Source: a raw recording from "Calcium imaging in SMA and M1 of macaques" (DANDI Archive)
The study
The authors image calcium in projection neurons in deep layers of the supplementary motor area (SMA) or primary motor cortex (M1) of four rhesus macaques, at rest or reaching to touchscreen targets for reward. They compare activity between conditions and test for synchrony and repeating sequences.

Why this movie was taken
It is one of many recordings in that collection, from an arm-reaching session of awake male macaque U, 4 years old, in M1. GCaMP6f, delivered by AAV, brightens as calcium rises with firing. A head-mounted one-photon miniscope images through an implanted gradient-index lens. Left: raw fluorescence, mostly out-of-focus glow. Right: same field, local dF/F with glow removed, above each pixel's 25th percentile in the clip, asinh scale from 0 (black) to +3.5% (white). Fine speckle is noise; tissue movement can outline vessels or steady spots. 150 frames, 0 to 29.77 s, about 0.2 s apart; 2 raw frames averaged per frame, pixels binned 4x4. The excerpt was placed around one randomly chosen event from the authors' table and may be uneventful. Reach times and scale are not given; motion and bleaching are not corrected; the view may be rotated or mirrored.

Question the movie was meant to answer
Which M1 neurons, if any, change their calcium signal during this part of a reaching session, when, and are any changes separate or together?

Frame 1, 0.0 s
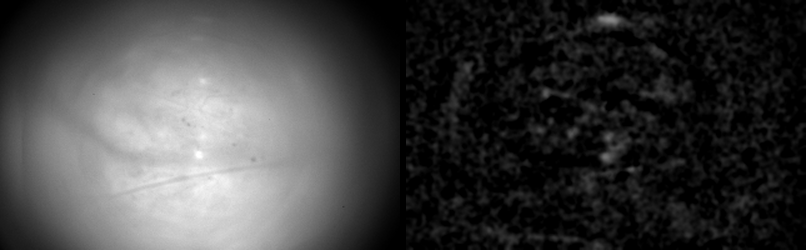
The tissue is deep-layer M1 of an awake, reaching macaque, where projection neurons turn local and long-range input into output, some of it bound for the brainstem and spinal cord. When such a neuron fires, calcium enters through voltage-gated channels and binds GCaMP6f. Fluorescence therefore rises quickly and then decays over a few hundred milliseconds or longer, so a burst appears as a brief, soma-sized brightening. The clip asks which cells do this, and whether they fire alone or together.

Blood vessels cross the labelled tissue as dark, branching lines, because haemoglobin absorbs light and the vessels hold no indicator. Two compact bright spots stand out from the diffuse glow of out-of-focus cells and neuropil; they are probably somata with strong expression or high resting calcium, since raw brightness alone does not show firing.

At this moment the population looks mostly quiet. The brighter spot carries a weak dF/F rise, with fainter patches just beside it, while the other spot shows no clear rise. This could be modest activity or the tail of an earlier transient, but a small tissue shift would also outline a steady bright cell. The stronger patch at the field's margin, away from any distinct soma, is more likely motion or a lens-edge effect. Later frames must show whether any signal rises and decays like calcium.

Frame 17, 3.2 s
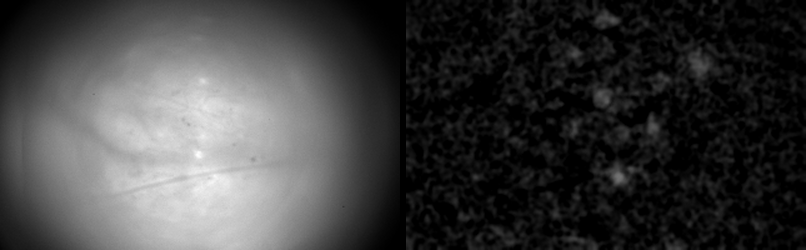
A few M1 neurons are probably starting to raise their calcium together, after about two seconds with no convincing transient. The clearest candidate lies just below the thin oblique vessel. GCaMP6f signal appears there by 2.6 s as a smear along the vessel and becomes a compact, soma-sized patch by 3.2 s. A second, rounder patch emerges at 3.2 s among the fine vessels above the brighter resting spot. Its shape suits a soma slightly out of focus, and a shifting vessel would more likely leave a streak. A fainter patch to its side had flickered earlier, so it is less certain. A broader glow farther out builds from about 1 s, possibly from deeper cells or neuropil.

The brighter resting spot loses its weak rise over the interval. It fades in place over about two seconds, which suits calcium clearing after earlier firing, though a slow focus drift could do the same. The margin patch dims slowly too, but its onset was never seen and no soma marks it, so an artefact remains likely. Shared input could recruit these neurons together, but no reach can be assigned.

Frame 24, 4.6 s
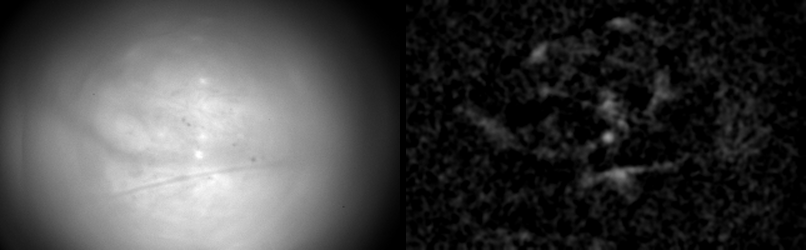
One M1 neuron now gives the first convincing calcium transient. It lies just above the brighter resting spot, and GCaMP6f signal appears there as a compact, soma-sized patch at 3.6 s, strengthens to about 4.2-4.4 s and is still clear at 4.6 s. A faint matching spot in the raw fluorescence, and its steady position while nearby outlines shift, support real calcium entry. A rise lasting about a second probably reflects repeated firing rather than one spike, since GCaMP6f would decay sooner.

Some surrounding signals look like tissue movement or changing vessel outlines. Curved streaks along the fine vessels change from frame to frame, the brighter resting spot flashes only at 4.0 s, and by 4.6 s the oblique vessel is outlined along much of its length.

The two patches that emerged together at 3.2 s fade by about 3.4-4.0 s and are both back by 4.4-4.6 s. The vessel outline makes the patch beneath it ambiguous, but weak shared activity remains possible. A fast fade does not exclude calcium, because GCaMP6f can halve in about a tenth of a second in cerebellar axon boutons (PMC12045362). The convincing neuron starts on its own schedule, apart from this pair.

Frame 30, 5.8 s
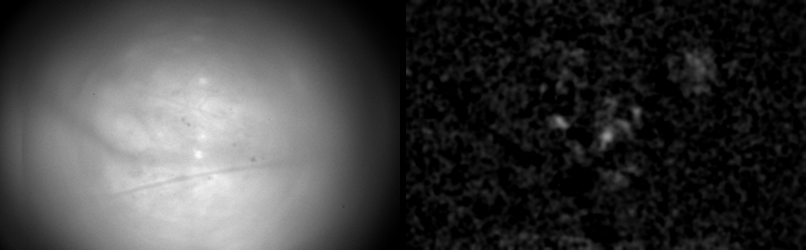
The M1 neuron above the brighter resting spot keeps its calcium high. Its compact GCaMP6f signal stays in place, with little change in strength, from 4.6 to 5.8 s. The elevation has now lasted about two seconds, which would require sustained or repeated firing, because calcium from a single burst should have begun to fade. The oblique vessel's outline has nearly gone by 5.8 s while this signal persists, so that vessel movement alone does not explain it. Still, a faint spot sits there in the raw view, and a slight lasting focus change could also hold it up, so the earlier label of a convincing transient awaits its decay.

A second patch beside it is less certain. It seems to drift between 5.0 and 5.4 s, unlike a soma, and only then settles, so it may be a shifting tissue edge or a newly active cell. A broad glow appearing farther away at 5.6-5.8 s could be out-of-focus cells or neuropil. The weak pair below the oblique vessel and among the fine vessels stays faintly raised to about 5.4 s and then fades, without a transient clear enough to prove joint firing.

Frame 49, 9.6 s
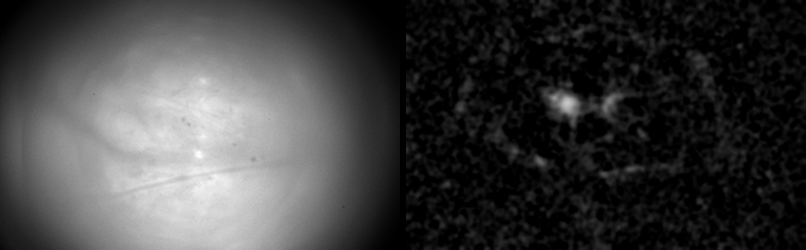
A different M1 neuron probably begins firing just as the first falls quiet. Between 9.0 and 9.6 s, GCaMP6f signal rises among the fine vessels, up and to the side of the first cell. It is the strongest signal so far, with a compact core and soft halo that suit a soma slightly out of focus, and a fast rise that suits calcium entry during a burst. The arc beside it and the outlined oblique vessel show that tissue is also moving, so its decay must confirm it.

The neuron above the brighter resting spot stays high to about 6.4 s, weakens by 7.0-7.6 s and is nearly gone by 9.0 s. That gradual loss fits calcium clearance as firing tapers, though its changing shape leaves room for movement. The two signals are separate in time.

The uncertain second patch shifts and breaks up, which favours a tissue edge over a cell. The distant broad glow fades, then returns at 8.4 s, source unresolved.

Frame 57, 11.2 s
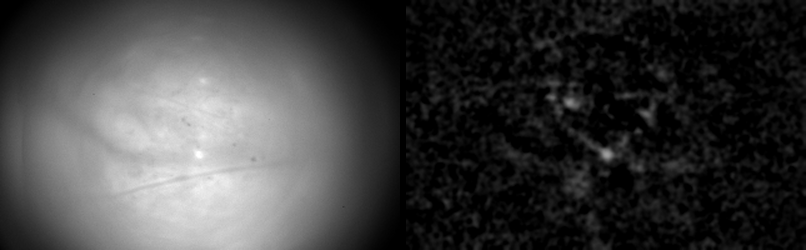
The second M1 neuron completes the clearest calcium transient so far: the decay the last note was waiting for is now visible. Its GCaMP6f signal keeps rising to a peak at about 9.8-10.2 s, then weakens through 10.4 and 10.6 s to a faint remnant by 11.2 s. The bright core stays in place while streaks around it appear, turn and vanish between frames, so local calcium entry explains it better than tissue movement does. The quick rise and roughly one-second fall suit a brief burst of firing, after which pumps and exchangers clear calcium and the indicator unbinds. The first neuron shows no comparable rise, so this cell appears to fire alone.

The brighter resting spot gains a weak signal from about 10.4 s, clearest at 11.2 s. A streak runs into it and this steady cell has flashed with movement before, so firing is unproven. A faint, diffuse glow below both cells could be out-of-focus neurons or neuropil.

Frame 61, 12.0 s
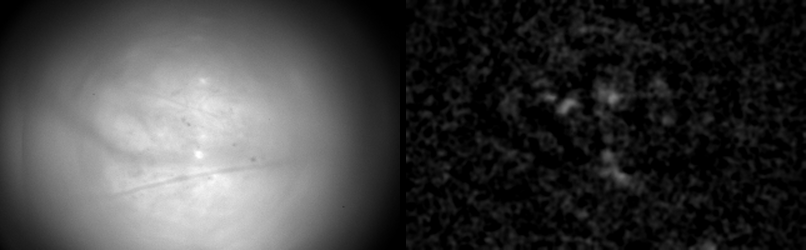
Two separate M1 sites begin to raise their calcium in the same frame, at 12.0 s. One lies among the fine vessels, between the two resting bright spots and nearer the dimmer one. Only a faint fleck is present close by at 11.8 s, but by 12.0 s GCaMP6f signal forms a core with a soft halo, suiting a soma slightly out of focus. The other is a faint oblique smear just below the oblique vessel, where nothing showed at 11.8 s. One frame cannot separate calcium entry from movement, so both must hold their place.

The patch left at the second neuron does not finish fading. It stays centred on the cell and nearly level to 12.0 s, although its outline bends into a band. A slow calcium tail or a little renewed firing explains its fixed place, while vessel edges crossing it could distort its shape.

The brighter resting spot weakens gradually from 11.2 s, over about a second after a rise of similar length. That suits a weak calcium transient, though its changing outline leaves focus change possible. Another patch above it shifts between 11.4 and 11.6 s and vanishes, unlike a soma.

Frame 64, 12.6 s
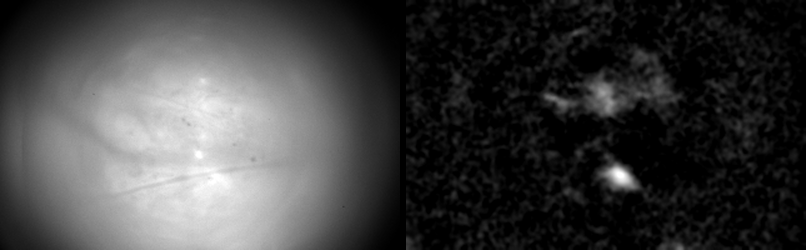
A third M1 neuron, just below the oblique vessel, is loading with calcium quickly, probably during a burst of firing. Its GCaMP6f signal climbs from a faint smear at 12.0 s to a compact, soma-sized patch at 12.2 s and keeps strengthening to 12.6 s, when it reaches the display's upper limit, as the second neuron did. The patch stays in place, the raw view brightens there too, and the vessel is not outlined along its length, so calcium entry fits better than movement. Its decay is still to come.

The candidate among the fine vessels climbs with it. Its rise starts in the same frame and proceeds at a similar pace, spreading into a broad glow with fainter signal to one side. Out-of-focus cells or neuropil probably contribute, and the glow reaches the dimmer resting spot. The two lie several soma-widths apart, so blur from one cell is an unlikely source of both. Shared input is a reasonable explanation for a joint onset, although one pairing at this frame rate cannot prove synchronous spikes. The second neuron's site shows only a thin streak, and the brighter resting spot shows no rise of its own.

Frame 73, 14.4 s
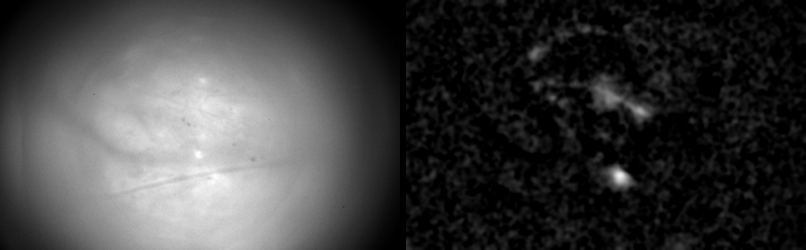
The third M1 neuron passes its calcium peak and begins a slow decline, the decay its identification was waiting for. Its GCaMP6f signal stays strong from 12.6 to about 13.2 s, then shrinks and dims gradually to 14.4 s, still centred on the same spot below the oblique vessel. Having risen within about 0.6 s, it falls much more slowly than GCaMP6f usually does after a single brief burst. Firing therefore probably continued at a falling rate while pumps and exchangers cleared calcium.

The candidate among the fine vessels plateaus to about 13.8 s and weakens by 14.4 s, roughly in step with the third neuron. This strengthens the case for an out-of-focus active soma, or a patch of deeper cells and neuropil, sharing its drive. The broad glow to its side fades earlier, so it may have a different source. Their common onset and similar course suggest coordinated activity, but do not show whether spikes coincide.

The short streak beside the candidate at 14.4 s looks like a moving edge. A patch farther out flares at 13.2 and 13.8 s on the end of a thin arc. It keeps its place and dims over a few frames, so a weakly active cell is possible, but a vessel edge remains an alternative.

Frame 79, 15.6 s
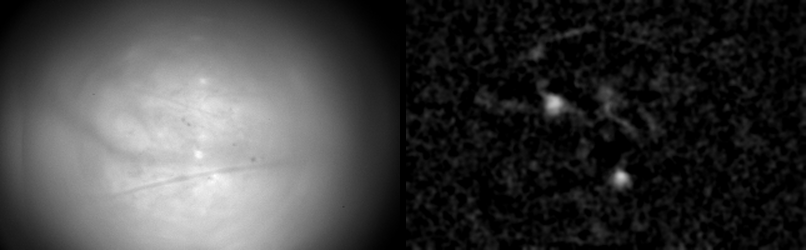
Another M1 neuron probably begins to fire while the third is still active. It lies among the fine vessels, across the fading candidate from the streak seen at 14.4 s. Only a faint smear marks the site at 15.4 s, but by 15.6 s GCaMP6f signal forms a compact, soma-sized core, an abrupt rise that suits calcium entry during a burst. Thin streaks change nearby in the same frame, so it must hold its place and decay.

The third neuron stays fixed below the oblique vessel and does not keep fading as the last note implied. Its signal holds through about 15.2 s and weakens only modestly by 15.6 s. An elevation lasting over three seconds suggests that renewed or continued firing offset calcium clearance.

The candidate between the resting bright spots fades unevenly into faint fragments, which fits an out-of-focus cell going quiet, blurred by movement. The two strong signals overlap, but their onsets are about three seconds apart, which argues against synchronous recruitment.

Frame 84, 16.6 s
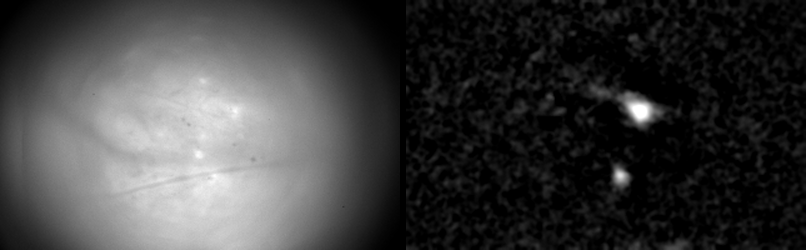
Another M1 neuron is loading rapidly with calcium, probably during a strong burst. It lies among the fine vessels, to one side of the two resting bright spots. Only changing streaks and a faint patch mark the area at 15.8-16.0 s. A compact GCaMP6f core then forms by 16.2 s and climbs in place to 16.6 s, the strongest signal so far. A distinct soma-sized spot brightens there in the raw view, and the core grows as nearby streaks fade, so calcium entry explains it much better than movement. No decay is visible yet. It is a different cell from the second neuron, which lies several soma-widths away on the other side of the resting spots.

The candidate from 15.6 s remains unresolved. It keeps its place at 15.8 s, then dims within about half a second, breaking into curves by 16.0 s and nearly gone by 16.6 s. A brief, weak burst would fade at that pace, but a passing tissue edge could also do so.

The third neuron stays elevated, more than four seconds after its onset, which suggests continued firing. A diffuse patch beside it at 15.8-16.0 s soon fades, its source unclear. The onset more than four seconds after the third neuron's argues against synchrony between these two.

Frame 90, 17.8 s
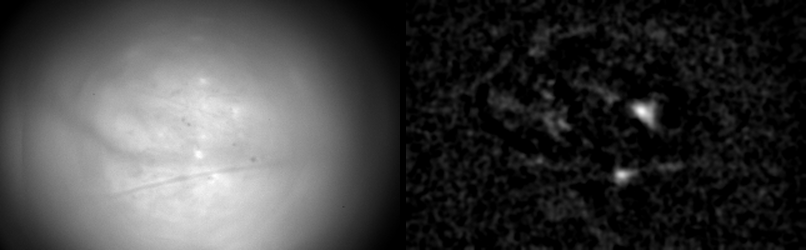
The strongly active M1 neuron among the fine vessels passes its calcium peak and begins to recover, supplying the decay that was missing at 16.6 s. Its GCaMP6f signal stays near maximal to about 16.8 s, then shrinks and dims steadily to 17.8 s around the same centre, while its spot in the raw view also fades. A rise within about half a second and a slower fall fit a strong burst, followed by calcium extrusion and indicator unbinding. The exact peak is uncertain because the core reaches the display's upper limit.

The third neuron, below the oblique vessel, dims only slightly and remains elevated more than five seconds after its onset. Continued low-rate firing probably replaces calcium as it is cleared, although a slight lasting focus shift could contribute.

Tissue movement probably accounts for the arcs that change between frames, and for the distorted outlines of both cells at 17.8 s, when the oblique vessel is outlined again. The neurons overlap in activity, but only the later one shows a fresh burst-like transient, so synchrony remains unsupported.

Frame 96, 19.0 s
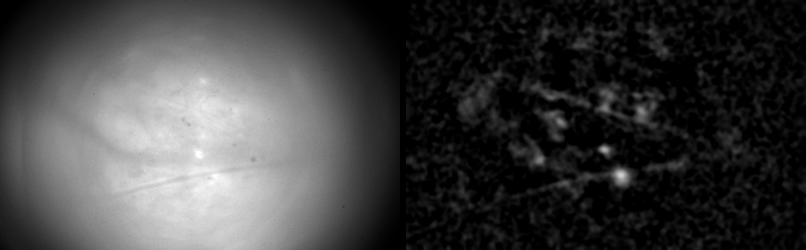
The strongly active M1 neuron among the fine vessels has almost finished recovering. Its GCaMP6f signal drops sharply by 18.0 s, stays as a weaker, round, soma-sized patch from 18.2 to 18.8 s, then shrinks to a faint, broken remnant at 19.0 s, when its spot in the raw view is also no longer distinct. Calcium clearance explains the overall fall. The pause in the middle could reflect a few late spikes, but tissue movement probably contributes to the uneven steps, since a streak crosses the site at 19.0 s.

The third neuron, below the oblique vessel, stops dimming and steps up modestly at 18.4 s, in the raw view as well, before holding nearly level to 19.0 s, seven seconds after its onset. A few added spikes would do this. The signal remains whether or not the vessel is outlined, so that frame-to-frame movement cannot account for it, though a lasting focus shift remains possible.

The paired short streaks farther along the fine vessels keep changing form, which favours vessel edges. The brighter resting spot appears only at 19.0 s, amid movement, so its firing is unproven.

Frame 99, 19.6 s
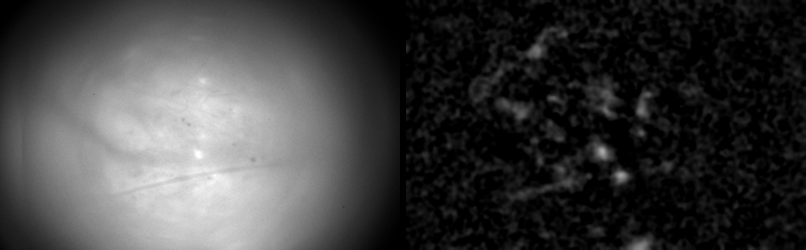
The M1 neuron at the brighter resting spot may be starting to fire. Its GCaMP6f signal is a small fleck at 19.0-19.2 s, then strengthens through 19.4 s into a soma-sized core with a soft halo at 19.6 s. A steady build-up over several frames suits calcium entry better than the single-frame flashes seen here before. However, the core shifts slightly, and a steady bright cell brightens in dF/F when tissue moves, so it must hold its place and decay.

A patch at the lower field margin grows over the same frames, from a trace at 19.2 s to clear signal at 19.6 s. It could be a cell cut off by the field edge, and its rise beside the resting spot's could reflect shared drive or shared movement.

The third neuron stays strong to 19.4 s and weakens clearly at 19.6 s, still in place. Its long-sustained firing may be tapering, but a drop in one frame, as its neighbour rises, could also be a small focus or position shift. Another patch sits on a changing arc, which favours a tissue edge. The signals among the fine vessels remain weak and fragmented, with no convincing new burst.

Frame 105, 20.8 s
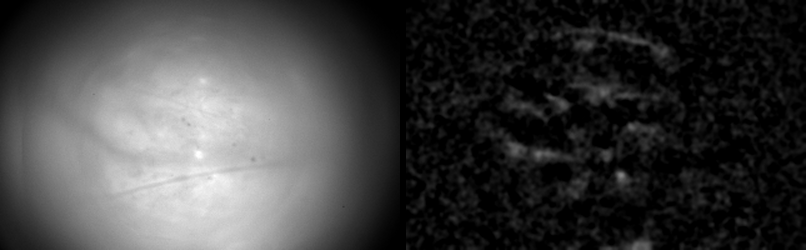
M1 shows no strong new transient here, while three cells that were raised at 19.6 s fade at their own rates. The brighter resting spot's GCaMP6f signal falls by 19.8-20.2 s, partly revives as a small core at 20.4-20.6 s, and is faint by 20.8 s. GCaMP6f can fall by about half within 0.2 s of a brief burst (PMC12045362), so this pace does not exclude calcium. Changing streaks run into the core, so firing remains possible rather than shown.

The third neuron, below the oblique vessel, stays in place and weakens over about a second to a faint remnant at 20.6 s, then partly recovers at 20.8 s as the resting spot dips. The slow fall suits tapering firing, while the last opposite step could come from a small local shift or focus change, or from chance.

The lower-margin patch reaches a peak at 19.8 s and then weakens gradually, which fits a cell at the field edge clearing calcium. A long arc above the fine vessels and roughly parallel bands appear by 20.8 s. The field as a whole barely moves, so these outlines probably reflect local distortion or changing vessel calibre rather than a shift of the whole tissue.

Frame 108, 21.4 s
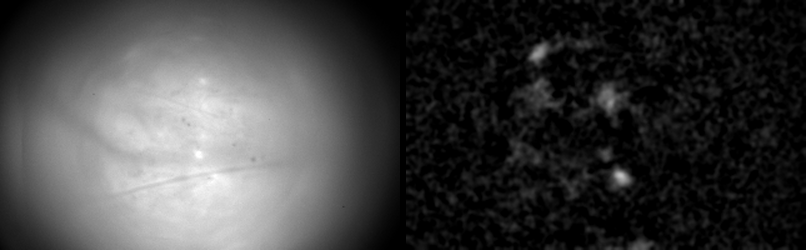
The third M1 neuron, below the oblique vessel, is regaining its calcium signal. Its GCaMP6f patch brightens in place from 20.8 to 21.0 s, dips slightly at 21.2 s and is strong and compact by 21.4 s. The parallel bands and long arc break up over the same interval, so a small local shift or focus change may have helped, but fresh firing explains a rise confined to the soma more simply.

The candidate between the resting bright spots brightens alongside it, as it did at 12.0 s. A vague band there at 20.8 s becomes a rounder patch by 21.2 s and gains a core at 21.4 s, as the streaks around it fade. This gradual build-up suits an out-of-focus soma or a group of deeper processes. A repeated joint rise supports a shared drive to the two sites, although its decay must still confirm it.

A new oblique patch near the fading arc appears at 21.0 s and holds its place. Its abrupt onset and elongated shape leave a cell or a displaced tissue edge possible. Its overlap with the other two, while outlines are also changing, does not by itself show synchrony.

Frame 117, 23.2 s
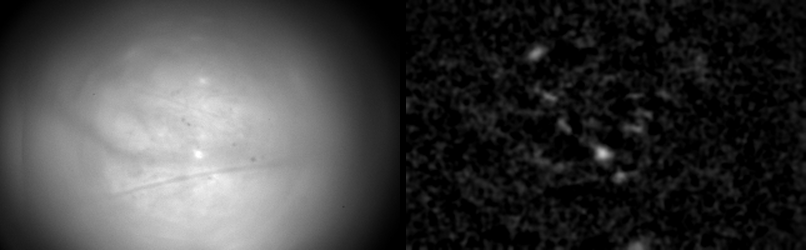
A further M1 neuron probably completes a calcium transient at the oblique patch, which the last note left open as a cell or a displaced edge. Its GCaMP6f signal strengthens from 21.4 s to a peak near 22.0 s, then dims through 22.8 s to a weaker patch at 23.2 s. It stays in place while nearby streaks change, and the smooth rise and slower fall suit a burst followed by calcium clearance. Its elongated shape and the faint arc attached at 22.0 s still leave room for movement.

The third neuron, below the oblique vessel, stays strong to 22.0 s and fades steadily to a faint remnant at 23.2 s. This decline begins before the brighter resting spot flares, so tapering firing is better supported than at 20.6 s.

The candidate between the resting spots weakens unevenly and is gone by 22.8 s, consistent with an out-of-focus cell blurred by movement. The brighter resting spot flares at 23.2 s after being absent at 22.8 s; given its history, firing remains unproven. The overlapping activity still does not establish synchrony.

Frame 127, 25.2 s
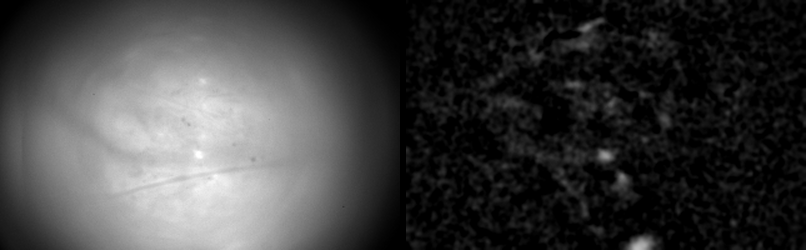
A cell cut off by the lower field margin probably gives a second, stronger calcium rise, after its weaker one at 19.8 s. Its GCaMP6f signal, low at 23.2 s, is strong by 23.6 s, peaks near 24.2 s and has clearly begun to fall by 25.2 s, holding its place while streaks elsewhere change. A fast rise and slower fall suit a burst followed by calcium clearance, although tissue sliding in at the edge is still possible.

The brighter resting spot, which flared at 23.2 s just before this cell, now holds its signal for about two seconds and is somewhat lower at 25.2 s. Firing is therefore more plausible than before.

The third neuron, below the oblique vessel, fades away by 24.0 s, finishing the decline it had already begun, and brightens again in a single frame at 25.2 s. The resting spot does not mirror that fade. It stays near one level while the third neuron falls to nothing, so calcium changes in each cell explain the pair better than one focus shift moving both.

The neuron at the oblique patch finishes fading by about 24.4 s, completing a decay that fits calcium clearance. Patches among the fine vessels change shape and vanish, which favours moving edges.

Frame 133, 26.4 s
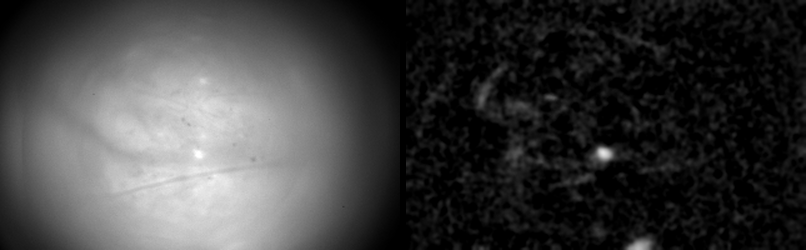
The M1 neuron at the brighter resting spot is probably firing more strongly, its best case for real activity so far. Its GCaMP6f signal holds at a moderate level from 25.2 to 26.0 s, then steps up to a compact core at 26.2-26.4 s, and its spot in the raw view also brightens slightly. The dimming noted at 25.2 s was therefore a pause, not the start of a decay. The core stays nearly in place while streaks elsewhere change, which suits renewed calcium entry.

The third neuron, below the oblique vessel, meanwhile completes a small transient of its own. It rose within one frame at 25.2 s and fades smoothly to almost nothing by 26.4 s, the fast-rise, slow-fall course of a brief burst. The resting spot stays level through most of this fade, so a shared focus shift is a poor explanation, although part of the vessel is outlined at 26.0 and 26.4 s and a small local shift cannot be excluded.

The cell at the lower margin has dropped below its peak and now holds a plateau, which suggests that some firing continues. A curved edge near the larger vessel grows but keeps changing form, which favours tissue movement.

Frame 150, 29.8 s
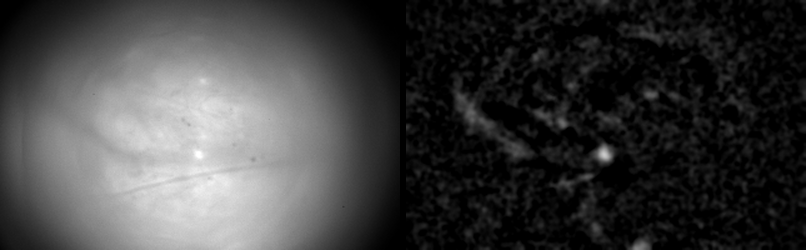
The M1 neuron at the brighter resting spot probably passes a calcium peak and starts to recover, giving the decay the last note lacked. Its GCaMP6f core is strongest near 26.8 s, then dims gradually through 28.0 s to a weaker but still clear signal at 29.8 s, staying in place. The spot stands out more from its surroundings in the raw view as well, and the field's tiny shifts are far too small to produce this. The third neuron, below the oblique vessel, shows only a faint return around 27.6-28.2 s as this spot fades. Recovery is incomplete when the clip ends, so a focus contribution remains possible.

The neuron at the oblique patch probably fires again. Its signal jumps at 26.6-26.8 s at the same place as its 22.0 s peak, falls by about half within a second and revives weakly near 29.0 s. The sharp rise and slower fall suit two more bursts, although the nearby arc still changes.

The lower-margin cell also weakens slowly, consistent with falling activity. The band along the larger vessel at 29.8 s is probably an outline of that vessel.

Across the clip, most probable transients are staggered. The exception is the third neuron and the out-of-focus source between the resting spots, which rise and fall together repeatedly.

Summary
Deep-layer M1 projection neurons turn cortical input into motor output. When they fire, calcium enters and GCaMP6f brightens, then dims as pumps clear the calcium and the indicator unbinds. Over 30 s several cells probably became active, mostly at different times, among vessel outlines that often changed.

One cell above the brighter resting spot stayed elevated from about 3.6 to 6.6 s. A second, among the fine vessels, peaked at 9.8-10.2 s and faded to a remnant by 11.2 s. A third, below the oblique vessel, rose at 12.0-12.6 s, stayed raised, with dips, until about 23 s, and gave a small transient at 25.2 s. A broad, out-of-focus source between the resting spots rose with it. The strongest burst came from a different fine-vessel cell at 16.2-16.8 s, which recovered by 19.0 s. A cell at the oblique patch peaked near 22.0 and 26.8 s. A lower-margin cell peaked at 19.8 and, more strongly, 24.2 s. The brighter resting spot rose from 23.2 s to a peak near 26.8 s. Several other patches broke up or drifted, and were more likely moving tissue edges.

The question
The movie answers this largely. The clearest cells are the second (10.0 s), the third (from 12.0 s) and the burst at 16.6 s: each holds its place, brightens in the raw view and decays. The first cell (3.6-6.6 s), the oblique-patch cell and the late resting-spot rise are probable. The lower-margin cell is less certain, because the field edge cuts it.

Changes are mostly separate. The third and the bursting cell overlap at 16.6 s, but their onsets are about four seconds apart. The exception is the third neuron and the out-of-focus source: both start within the same 0.2 s frame at 12.0 s and vary together through the clip (correlation about 0.9, and about 0.8 both before and after the 12 s event). This shows co-activity on the scale of calcium signals, not synchronous spikes. Local movement limits confidence, and without reach times no change can be tied to behaviour.

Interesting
1. The third neuron stays raised for roughly ten seconds, whereas its fine-vessel neighbour recovers in about two. This could reflect tonic versus phasic firing, perhaps holding posture versus moving. In mouse M1, layer 5B output neurons raise or lower their firing during movement (PMC4451462). Confidence is moderate for the different durations and low for the roles. Test: motion-correct, infer spikes, and align to reaches, arm position and EMG across trials.

2. The third neuron and the out-of-focus source behave as a pair although they lie several soma-widths apart. They could share input, or the source could be deeper cells or neuropil driven by the same population; in one-photon endoscopy, out-of-focus light can create false correlations between nearby cells (PMC5871355). Confidence is high that the signals co-vary and low for the cause. Test: image at several depths, demix the sources, and check the pairing across the session. The third neuron and brighter resting spot tend instead to change oppositely, but at 23.4-26.0 s they do not mirror each other, and the opposition is weaker without local background subtraction, so inhibition is not shown.

3. The dimmer resting spot never gives a transient of its own, despite its steady brightness. It could be a silent neuron, or one whose heavy indicator expression or poor health blunts its response; neurons with GCaMP6m-filled nuclei respond less in mice (PMC9699699). Confidence is low, since this is one short clip. Test: follow it across sessions, and check for nuclear GCaMP in histology.

